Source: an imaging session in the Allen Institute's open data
# A small turn of the eye changes which somatostatin cells answer a familiar picture

One inhibitory cell in this mouse's visual cortex answered just one of eight familiar pictures, and it lost four fifths of that response when the mouse ran. It looked like a cell suppressed by locomotion. But each time this mouse ran, its eye turned by about five degrees, and a turn of that size in the resting mouse weakened the cell just as much. Once the eye had turned, running made little further difference.

Somatostatin (Sst) interneurons are often described as poolers, which sum the activity of their neighbours and return a broad blanket of inhibition. The eleven recorded here were more particular. Four strongly favoured a single picture. Three responded when a picture disappeared, and one was active in the gaps between pictures. In five, the response depended on small differences in where the eye pointed, and two others burst when the eye jumped. These are eleven cells in one session in one mouse, so they show what Sst cells can do, and not how common each behaviour is.

## The circuit and the experiment

Other work has established the outline of the circuit. Sst cells receive excitation from nearby pyramidal neurons and mainly inhibit their dendrites. In primary visual cortex (V1) they sum input over space and help suppress responses to large stimuli (Adesnik et al., Nature 2012). They prefer high contrast and are weakly selective for the orientation of gratings. They also exchange inhibition with a second class of interneuron, the VIP cells, which prefer low contrast (Millman et al., eLife 2020).

The mouse, a seven-month-old male, had been trained to lick for a reward when a repeating picture changed. It had seen these eight natural scenes, here called A to H, in 39 earlier sessions. This was its first passive session with them: the spout was withdrawn and nothing could be earned. For an hour a picture flashed for 250 ms every 750 ms, with grey in between. The picture changed 355 times, and 179 flashes were omitted. Five minutes of grey screen came before and after, and the session ended with ten showings of a 30-second film. The mouse was head-fixed on a disc and ran for 45% of the hour, typically at 33 cm/s.

Two-photon imaging followed the calcium indicator GCaMP6f about eleven times a second in four areas at once. Four cells lay in V1, 160 µm deep. The rest lay in higher visual areas: three in the lateromedial area (LM, 240 µm), two in the anterolateral area (AL, 275 µm) and two in the anteromedial area (AM, 205 µm). Area and depth are thus confounded. Responses are given as percentage rises over a cell's resting fluorescence (ΔF/F), which drifted, so sizes are approximate.

## Sst cells divide up the pictures and the time between them

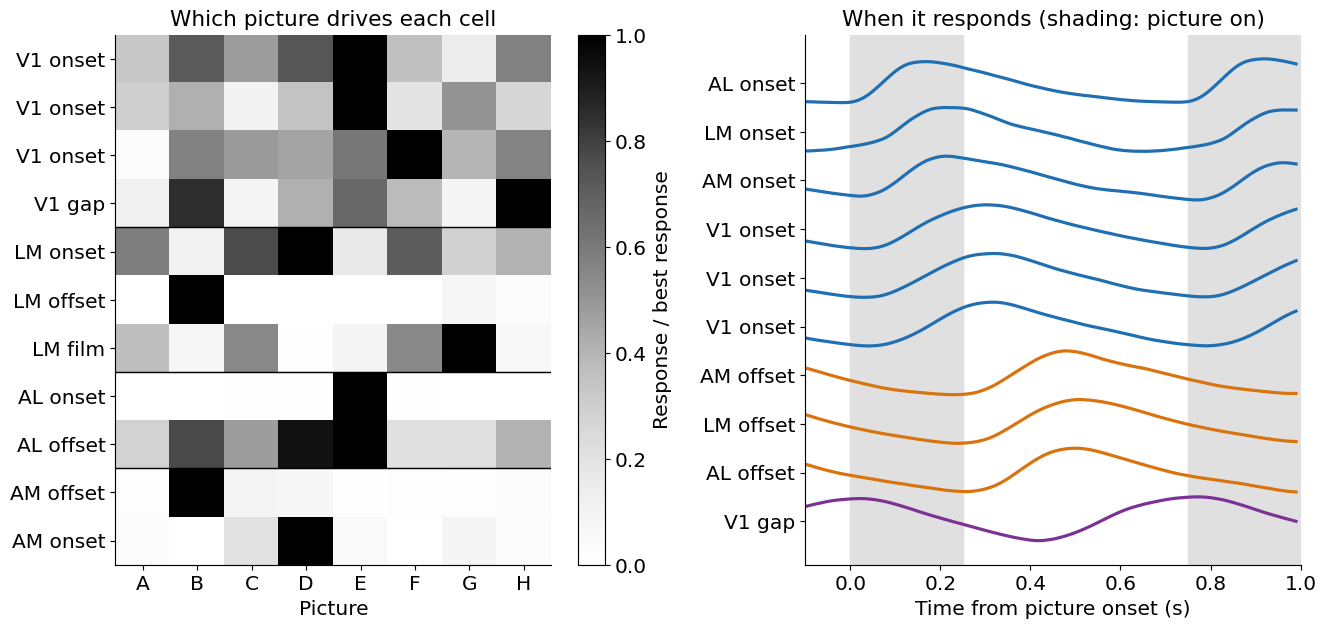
All eleven cells distinguished among the pictures better than chance, but their breadth differed greatly. Each V1 cell gave at least half its best response to two, three or four pictures. Four of the seven cells in higher areas did so for only one, and their best picture drove them at least about five times as strongly as the runner-up. One AL cell gave 110% to picture E and nothing measurable to the other seven.

The cells also took turns. Six "onset" cells responded to a picture's arrival. The three in higher areas reached half their peak in 80–120 ms, sooner than the three in V1, which took 160–190 ms. Three "offset" cells, one in each higher area, rose only after the picture had gone, reaching half their peak 120–130 ms after its disappearance. One V1 "gap" cell rose later still, reaching half its peak about 320 ms into the grey. The eleventh, in LM, barely responded to flashes and is called the film cell. With only one flash duration, an offset response cannot be strictly separated from a very late onset response.

The offset responses were not anticipation of the next flash. When the picture changed, these cells first responded after the new picture had been shown, and when a flash was omitted, the response that would have followed it was missing. Nor were the responses borrowed from surrounding tissue, whose flash-locked signal was about a tenth of the cell body's or less in all but the two most weakly driven cells.

A probable explanation is that each cell draws its effective input from a limited group of pyramidal neurons with similar preferences, and that a high threshold sharpens the result. The pictures were matched for overall brightness, but stray screen light and the pupil both suggest that some were locally brighter, B most of all. The LM and AM offset cells, which both preferred B, may just signal dimming. Whatever its origin, Sst activity continues through the grey interval, and which cell supplies it depends on the picture just seen.

## A few degrees of eye position switch responses on and off

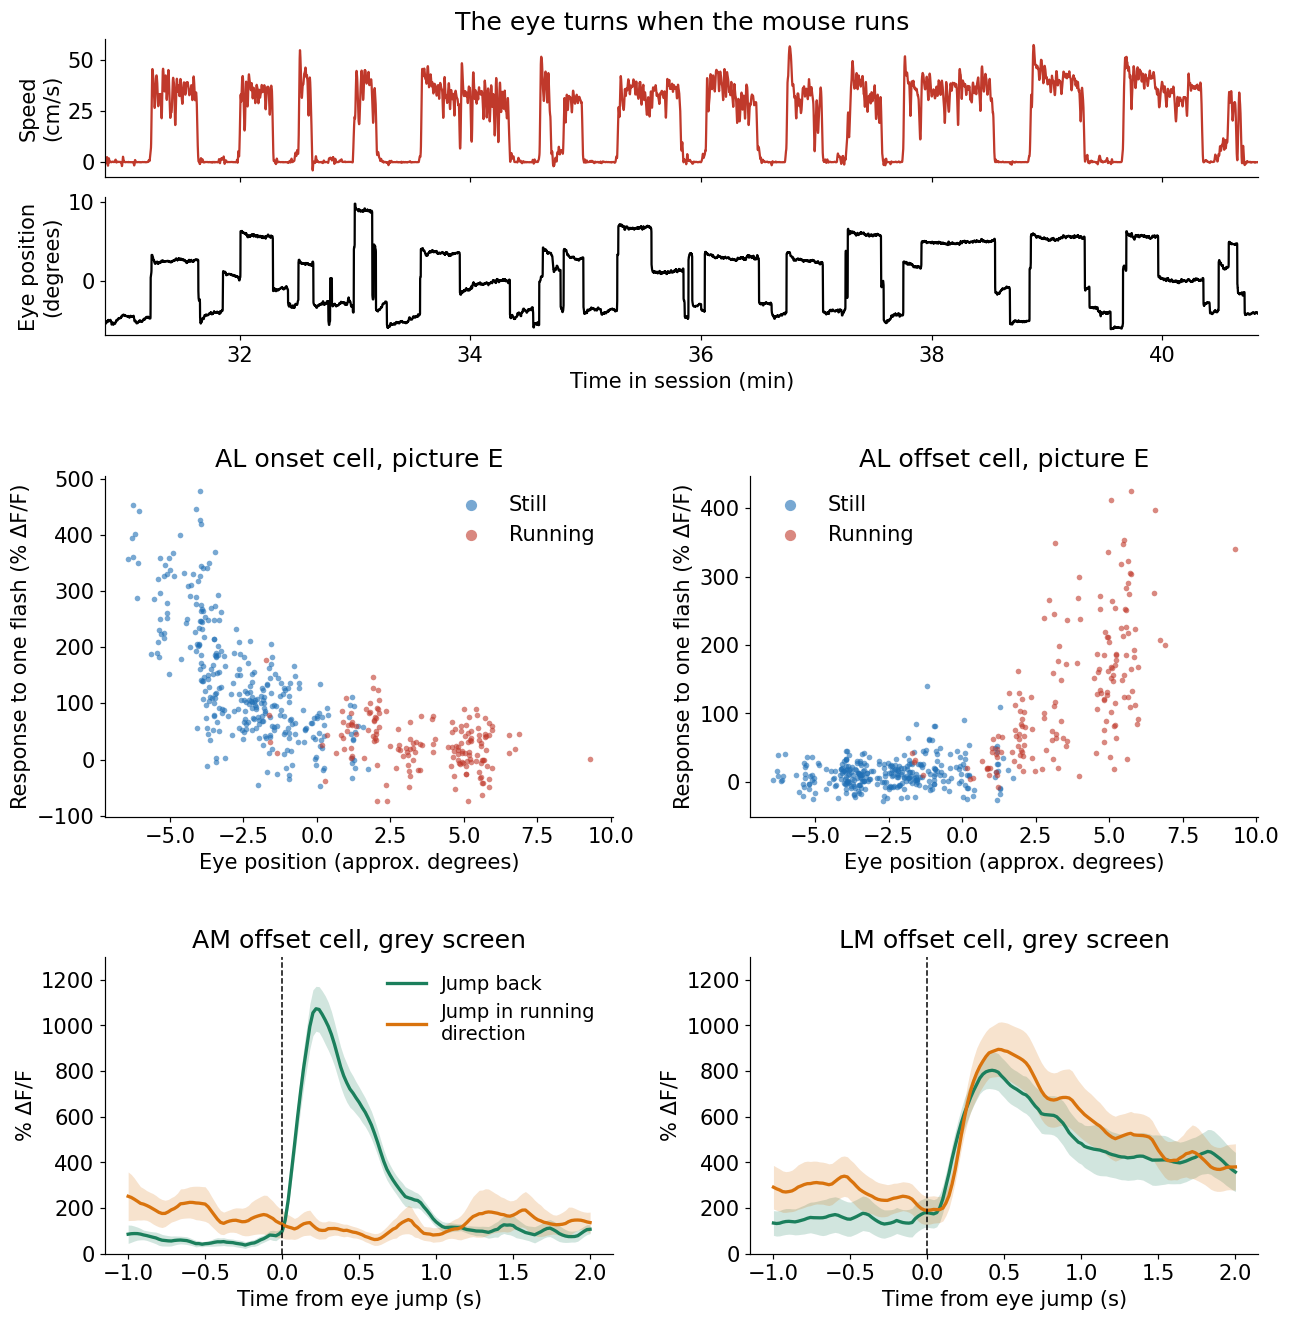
The eye moved horizontally in the same direction at all 55 clear starts of running, and moved back at 63 of 65 stops. The typical step was about five degrees, estimated from the size of the eye on camera.

The AL onset cell responded to picture E with 142% at rest and 27% during running. Yet among resting flashes alone, its response fell from 285% to 46% across about five degrees of eye position (rank correlation −0.76 over 322 flashes). The relation remained strong, at −0.69, after allowing for pupil size, brain movement, repetition and time in the session. Where resting and running eye positions overlapped, the responses were similarly weak: 41% at rest and 38% during running. Running never coincided with the cell's best positions.

Single eye movements gave a direct test. On 37 occasions the eye jumped between two consecutive flashes of E, and on 31, including all seven at rest, the next response changed in the predicted direction.

The AL offset cell, in the same field of view, did the opposite for the same picture. It was nearly silent at the eye positions that suited the onset cell, and grew stronger as the eye turned away from them, even among running flashes alone (correlation 0.68). Its best positions were reached almost only during running, so it may need both. As the mouse set off and its eye turned, the response to picture E thus passed from one inhibitory cell to another and came 300 ms later.

Five cells showed a substantial dependence on eye position: both AL cells and the three V1 onset cells. In these, it predicted an additional 8–13% of the variance in held-out flash responses, beyond picture, running, pupil, brain movement, repetition and time. Running added at most 2% of its own in those cells. Pupil size added less than 1% in any of the eleven, although the pupil was 19% wider during running.

The likely mechanism is simply that a turn of the eye slides a different part of the scene over each cell's receptive field. In one V1 cell the same turn strengthened the responses to A and C and weakened the response to B, which a uniform change of gain would not do. Receptive fields were not mapped, however, and a signal about eye position itself is not excluded.

Two other cells answered the jump itself, even on a blank grey screen. There the AM offset cell burst after 19 of 20 jumps back toward the resting position, averaging about 800%, three times its usual response to B. It ignored all 18 jumps the other way. The LM offset cell burst after 29 of the 38 jumps, in either direction. V1 is known to receive a direction-specific eye-movement signal from the thalamus (Miura and Scanziani, Nature 2022). These cells may receive something similar, or may see the screen's edge move.

## Running amplifies most cells, and preferences hold within each state

The eye does not explain everything. For the same pictures in the same ten minutes, eight cells responded 1.6 to 3.8 times as strongly during running as at rest. Four of these mix this effect with that of eye position, but the LM and AM offset cells give a cleaner view. With eye position matched as well, running multiplied the LM cell's response by 2.3 and cut the AM cell's to 0.36 of its resting size. Eye jumps did not explain this. Two cells with the same favourite picture and the same timing therefore had opposite relations to running.

Running is known to strengthen the visual responses of Sst cells (Pakan et al., eLife 2016), probably in part through their pyramidal input. That study found a similar boost on a plain grey screen, though not in darkness. The V1 onset cells here differed: on the final grey screen only one of the three was more active when the mouse ran. The suppressed AM cell might be dominated by inhibition from VIP cells, which running recruits. That is a guess, though molecular subtypes of interneurons are known to differ in their dependence on state (Bugeon et al., Nature 2022).

Preferences were stable over the hour. Ten of the eleven cells had the same best picture in both halves, and the median correlation between early and late preferences was 0.91. Behaviour could matter more than time. The AL offset cell preferred D at rest and E during running, and its two sets of preferences were unrelated (correlation −0.01). Yet each set was reproduced from one half hour to the next, at 0.96 and 0.86. One V1 cell likewise switched from E to C. Both were sensitive to eye position. Since the mouse ran for 14% of the first ten minutes and 80% of the last, such switches could easily be mistaken for slow drift in the circuit.

## One V1 cell is active when the screen is blank

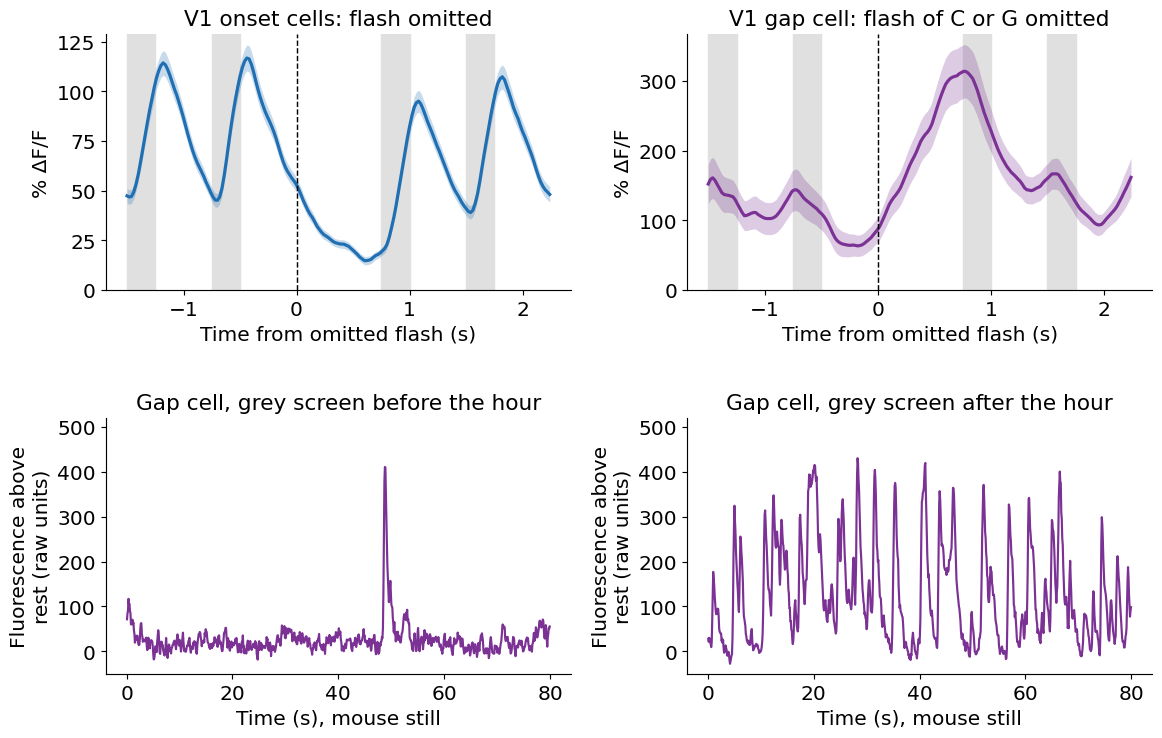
When a flash was omitted, the three V1 onset cells simply faded toward rest. The gap cell was the only one of the eleven to become more active, averaging 424% after an omission against 275% at the same point of an ordinary cycle. After its two least effective pictures, C and G, an omission let it climb from 103% to 297%, and it rose on 41 of 48 such occasions. After its best pictures it was already high and stayed about there. The next flash brought it down.

This resembles the ramping that VIP cells show between familiar pictures and through omissions (Garrett et al., eLife 2020), and is unexpected in a cell labelled as Sst. It need not signal a violated expectation. The cell was also active on the final grey screen, when nothing was due, and the film silenced it except during its darkest passage. The simplest reading is that pictures inhibit it and that it rebounds when the screen goes blank. Light may matter as well as contrast, since the rebound was larger after pictures that stray light marked as brighter (rank correlation 0.90 across the eight).

The cell also changed during the session. With the mouse still and its pupil in the same size range, it was clearly active for 7% of the time on the first grey screen and 50% on the second. By then it produced large, irregular bursts roughly every four seconds. Under the film the figure dropped back to 3%, so the cell remained under visual control. An hour of repeated suppression may have raised its excitability. But it also lost two thirds of its resting brightness, so an effect of prolonged illumination cannot be excluded. Neither can mistaken identity, since this mouse line also labels some fast-spiking interneurons (Hu et al., Frontiers in Neural Circuits 2013).

## Repetition and film separate the cells again

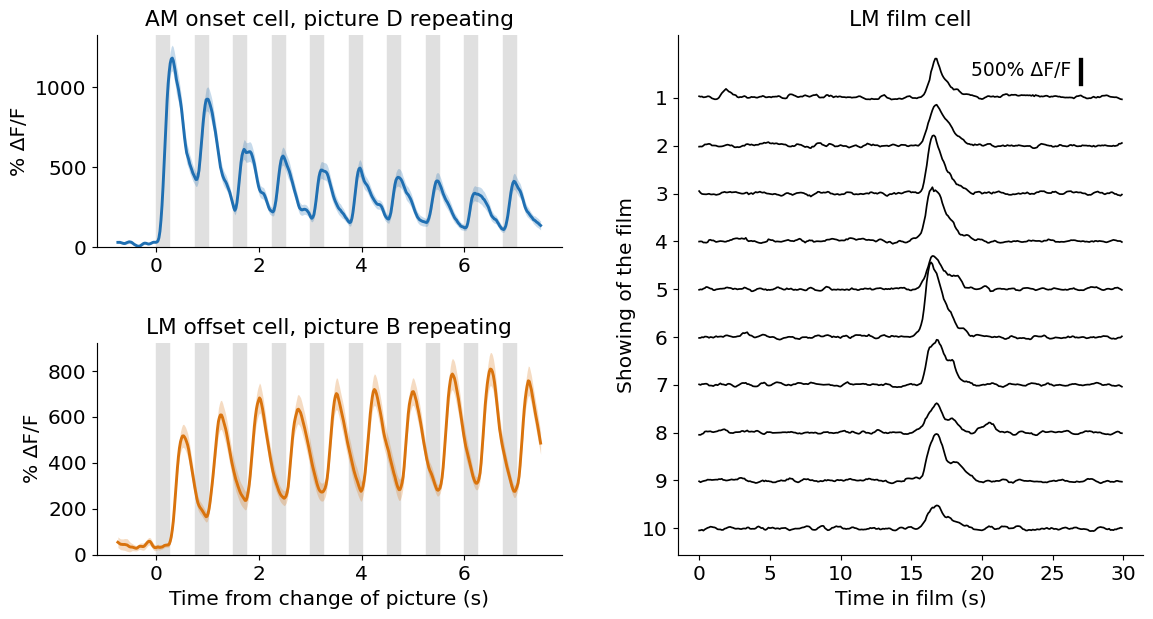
Even after 39 sessions, and with no reward at stake, the AM onset cell strongly marked the arrival of its picture, D. Allowing for calcium left over from earlier flashes, its response fell to 60% of the first by the second flash and to 29% by the sixth to tenth. Part of this came from changes in behaviour, but with running state and eye position steady it still fell to 45%. It was not a general change detector: a change to C gave two fifths as much, and changes to B or F did nothing.

Other cells adapted less. The AM offset cell fell to about half, though less clearly when behaviour was steady, and the LM onset cell to about two thirds. The four V1 cells kept 90–107% of their first response to their best picture, but only about three quarters across all eight. The LM offset cell held its response or grew slightly. The AL onset cell appeared to double with repetition, but most of that vanished when running and the eye were steady. Depression in picture-specific input is a plausible cause of the declines. The responses that persisted fit reports that Sst cells stay engaged by familiar stimuli (Hayden et al., Journal of Neuroscience 2021), although no novel pictures were shown here.

All seven cells in V1 and LM followed the film reliably, with correlations of 0.53–0.95 between showings. The four in AL and AM hardly followed it at all, at 0.17 or less. Averaged over half a second, the LM film cell had exceeded 300% only once in the preceding 70 minutes. It then did so on all ten showings, always about 17 seconds in, averaging nearly 900% in a transient about 1.4 seconds wide. Its near silence during the pictures reflected selectivity, presumably for a feature or motion they lacked. The indifference of the AL and AM cells may have the same cause, although the mouse was mostly still by then and the AL onset cell had dimmed considerably.

## Eleven inhibitory cells can name the picture

From one flash and the grey that followed, a linear readout of all eleven cells identified the picture on 69% of held-out trials, against 12.5% by chance. On the first flash of a new picture, with no help from the calcium of earlier repeats, it gave 55%. Over all flashes, one cell gave 23% on average, three gave 36%, six gave 53% and nine gave 64%. Running speed, pupil and eye position together gave only 15%, so the cells were not merely reporting behaviour. Their signals during the grey alone, free of stray light from the pictures, gave 65%, partly from late responses and partly because calcium lingers.

The same readout did better during running, at 82% against 54% at rest. The code was also partly different. A readout trained only during running identified 40% of resting flashes, whereas one trained at rest identified 62%. The same cells told running from rest with 81% accuracy, but only 67% from their flash-locked responses. Some of the higher figure probably reflects small shifts of the brain in the focal plane.

So few cells suffice probably because they prefer different things and fluctuate largely independently. With picture and behaviour accounted for, cells in different areas had a median correlation of 0.01. The three V1 onset cells shared more, 0.12–0.26, as expected from common local input. The one clear link across areas, 0.16 between the LM and AM offset cells, came largely from their bursts after eye jumps and fell to 0.07 without them.

## The mouse stopped for some pictures and ran for others

The pictures also steered behaviour, although nothing could be earned. When the picture changed to C, D or E during a run, the mouse had stopped three to six seconds later on 34 of 68 occasions. For the other five pictures it stopped on 14 of 110. From rest, it started running after 3 of 54 changes to those three pictures, and after 29 of 97 changes to the others. Slowing was visible within 400 ms. The grouping was found after the fact, but the differences among all eight pictures exceeded shuffles (p < 0.001) and recurred in both halves of the hour (correlation 0.75).

One guess is that stopping is a remnant of the trained habit of pausing to lick, which some pictures still release. There is no evidence that the recorded cells cause it. The AM onset cell responded about equally to the arrival of D whether or not the mouse then stopped.

This behaviour does, however, close a loop. Picture E tended to stop the mouse, stopping turned the eye back, and that eye position brought the AL onset cell into play while the offset cell beside it fell quiet. Which Sst cell was active thus depended on the picture twice: once through the image itself, and again through the movements it provoked.

